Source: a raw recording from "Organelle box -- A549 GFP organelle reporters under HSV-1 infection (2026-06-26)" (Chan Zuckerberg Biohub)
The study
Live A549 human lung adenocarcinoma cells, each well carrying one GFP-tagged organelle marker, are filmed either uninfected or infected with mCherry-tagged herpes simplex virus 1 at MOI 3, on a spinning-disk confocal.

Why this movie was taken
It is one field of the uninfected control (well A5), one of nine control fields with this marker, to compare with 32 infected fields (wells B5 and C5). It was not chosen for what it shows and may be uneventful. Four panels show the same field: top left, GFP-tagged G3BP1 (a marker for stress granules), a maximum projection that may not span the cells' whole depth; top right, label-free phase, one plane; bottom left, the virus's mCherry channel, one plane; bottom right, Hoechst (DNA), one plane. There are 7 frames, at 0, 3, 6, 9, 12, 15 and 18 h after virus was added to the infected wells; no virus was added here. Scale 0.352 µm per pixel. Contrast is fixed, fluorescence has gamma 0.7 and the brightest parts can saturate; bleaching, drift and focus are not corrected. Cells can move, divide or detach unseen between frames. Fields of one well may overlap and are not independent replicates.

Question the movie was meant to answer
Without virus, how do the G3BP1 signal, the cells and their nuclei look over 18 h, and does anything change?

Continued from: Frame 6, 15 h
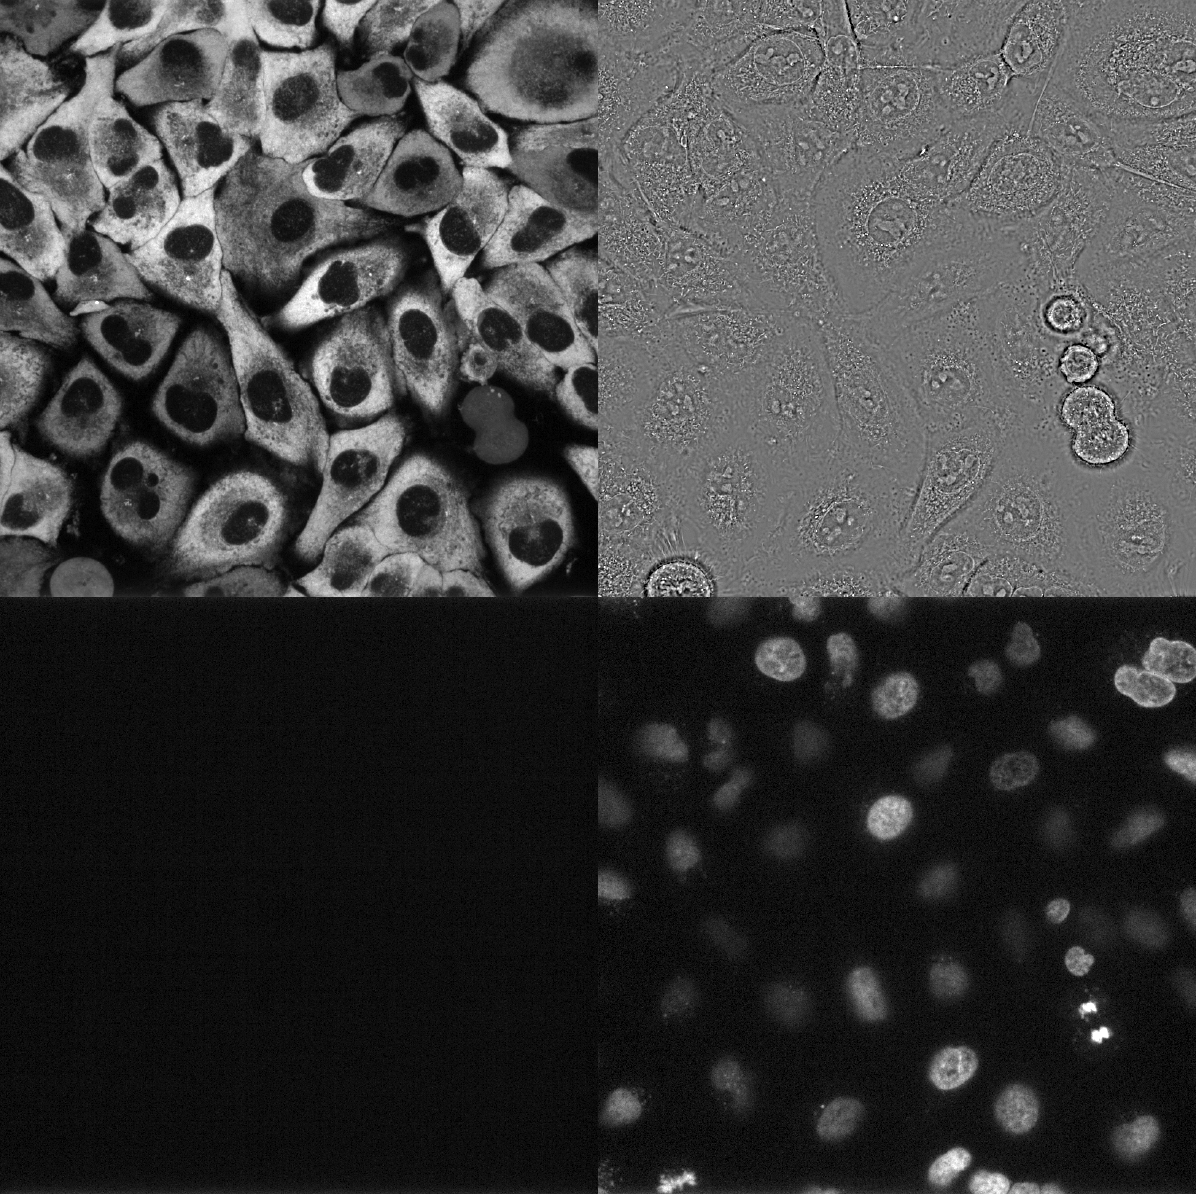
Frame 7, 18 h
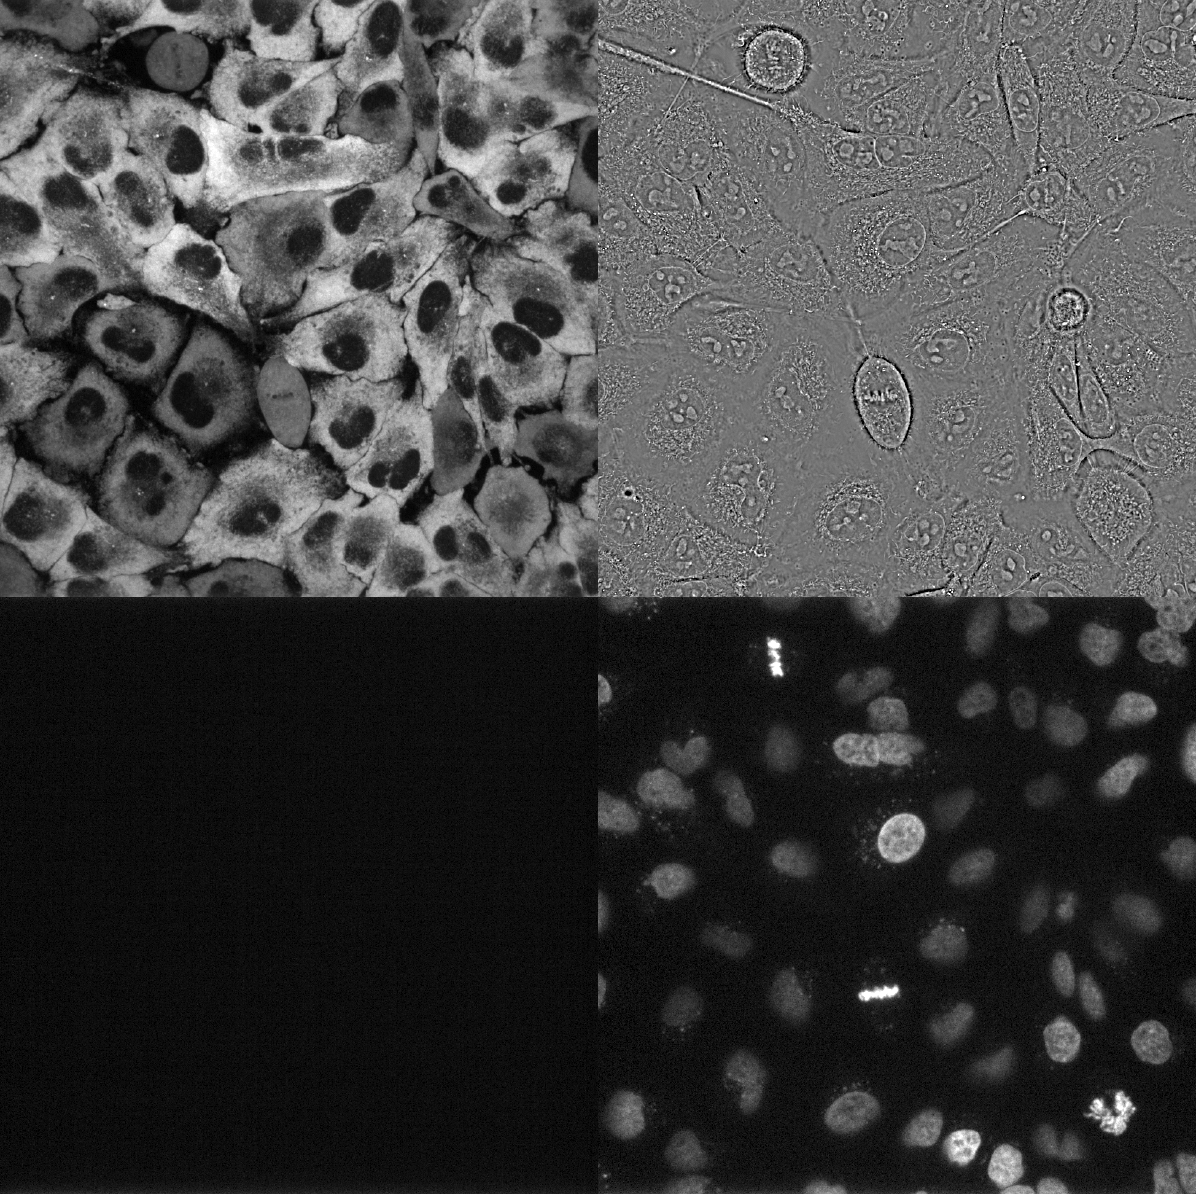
The cells are still cycling at the end of the 18 h, and their divisions keep crowding the monolayer. Two have chromosomes aligned in metaphase plates. The central one is probably the long interphase cell seen here at 15 h. It has shortened into an oval held by a retraction fibre, with its plate across the long axis, so the spindle probably lies along the cell. Its G3BP1 is now little more than half as bright as that cell's cytoplasm was at 15 h, as if rounding and mixing with the nuclear volume dilute it in the imaged planes. A third, toward the field edge, is in prometaphase: its chromosomes are condensed into a ragged, open ring and its G3BP1-free nucleus is gone while it is still only partly rounded.

The weakly labelled pair dividing at 15 h has probably become two separate dim cells with rounded nuclei that exclude G3BP1 poorly, again fitting recent mitotic exit. A strongly labelled elongated cell shows two abutting nuclei within one outline, so it is probably binucleate, through failed cytokinesis or fusion, unless two cells overlap. Lobed nuclei and the small extra void persist. Only one of the two probable apoptotic bodies remains clear; the other may have detached or been engulfed.

G3BP1 stays smooth with sparse specks, and mCherry stays dark. Across the sampled times, growth, division and occasional death proceed here without a visible stress-granule response.

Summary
G3BP1 is an RNA-binding protein that condenses with untranslated mRNA into stress granules when translation initiation stalls. In these uninfected A549 cells it stays dispersed in the cytoplasm at every sampled time. Meanwhile the cells move, divide and fill their space. At 0–3 h they are subconfluent, and one crawls away from a long anchored tail. By 6 h more of them touch, one cell at the field edge is probably in late anaphase, a new pair has probably just divided, and one rounded body looks apoptotic. By 9 h three pairs are in late division, the central one probably from the tailed cell, and two cells with split nuclei have probably divided into four daughters, which flatten by 12 h. More cells are in mitosis at 12 and 15 h. At 18 h two cells have metaphase plates and a third is in prometaphase. The field then holds more than twice as many nuclei as at 0 h (about 60 against about 26), through division and probably some immigration. G3BP1 spreads through the whole cell once the nuclear envelope breaks down and is excluded again as daughter nuclei mature. mCherry stays dark.

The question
Without virus, G3BP1 remains smooth and mainly cytoplasmic, with sparse juxtanuclear specks but no visible stress-granule response; all seven frames support this. The reporter can show one: two infected fields contain cells with clusters of many bright granules from 6 h, which this field never shows. The cells do change: 0 and 18 h show the rise in density, 9, 12, 15 and 18 h (and probably 6 h) show mitosis, and 6 and 15 h best show probable death. Two other control fields of this well also gained nuclei, by nearly twofold. Part of the widening of G3BP1 outlines after 3 h reflects the imaged plane, since some cells' phase footprints hardly change. Most nuclei are oval and many are lobed, including at 0 h. The movie therefore answers the question clearly for visible morphology in this field, but only partly for G3BP1 behaviour in general. Granules lasting less than 3 h, or too small to resolve, could be missed, and total G3BP1 per cell was not measured. One field cannot represent the well, a known stressor was not tested, and the two infected fields viewed start much denser than this one.

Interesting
1. Abnormal nuclei persist and reappear after division. A probable daughter of a split-nucleus cell keeps two lobes and a small extra body (12–18 h), a large cell near the field edge appears binucleate at 9, 12 and 15 h, and a bright elongated cell appears binucleate at 18 h. Segregation errors or failed cytokinesis could explain this; I am confident of the shapes, not the causes. Minute-scale histone imaging with lamin and centromere staining would test it.

2. Rounded mitotic cells often look dimmer and more uniform in G3BP1 than their neighbours (12, 15, 18 h). The central metaphase cell at 18 h is little more than half as bright as its probable precursor at 15 h, whereas the pair dividing at 15 h came from a cell that was already dim. Mixing with the former nuclear volume and rounding may dilute the signal, but low expression and incomplete depth sampling contribute. Confidence is moderate. Integrating full-depth G3BP1 signal in tracked cells would separate these.

3. Specks recur beside nuclei, often near notches. They could be reporter aggregates, lysosomal material or small RNA granules; excess G3BP1 alone can drive granule assembly in other work [PMC13036192]. I am sure they recur, unsure what they are. Staining endogenous G3BP1, poly(A) RNA, LAMP1 and pericentrin, with arsenite and cycloheximide controls, would help identify them.

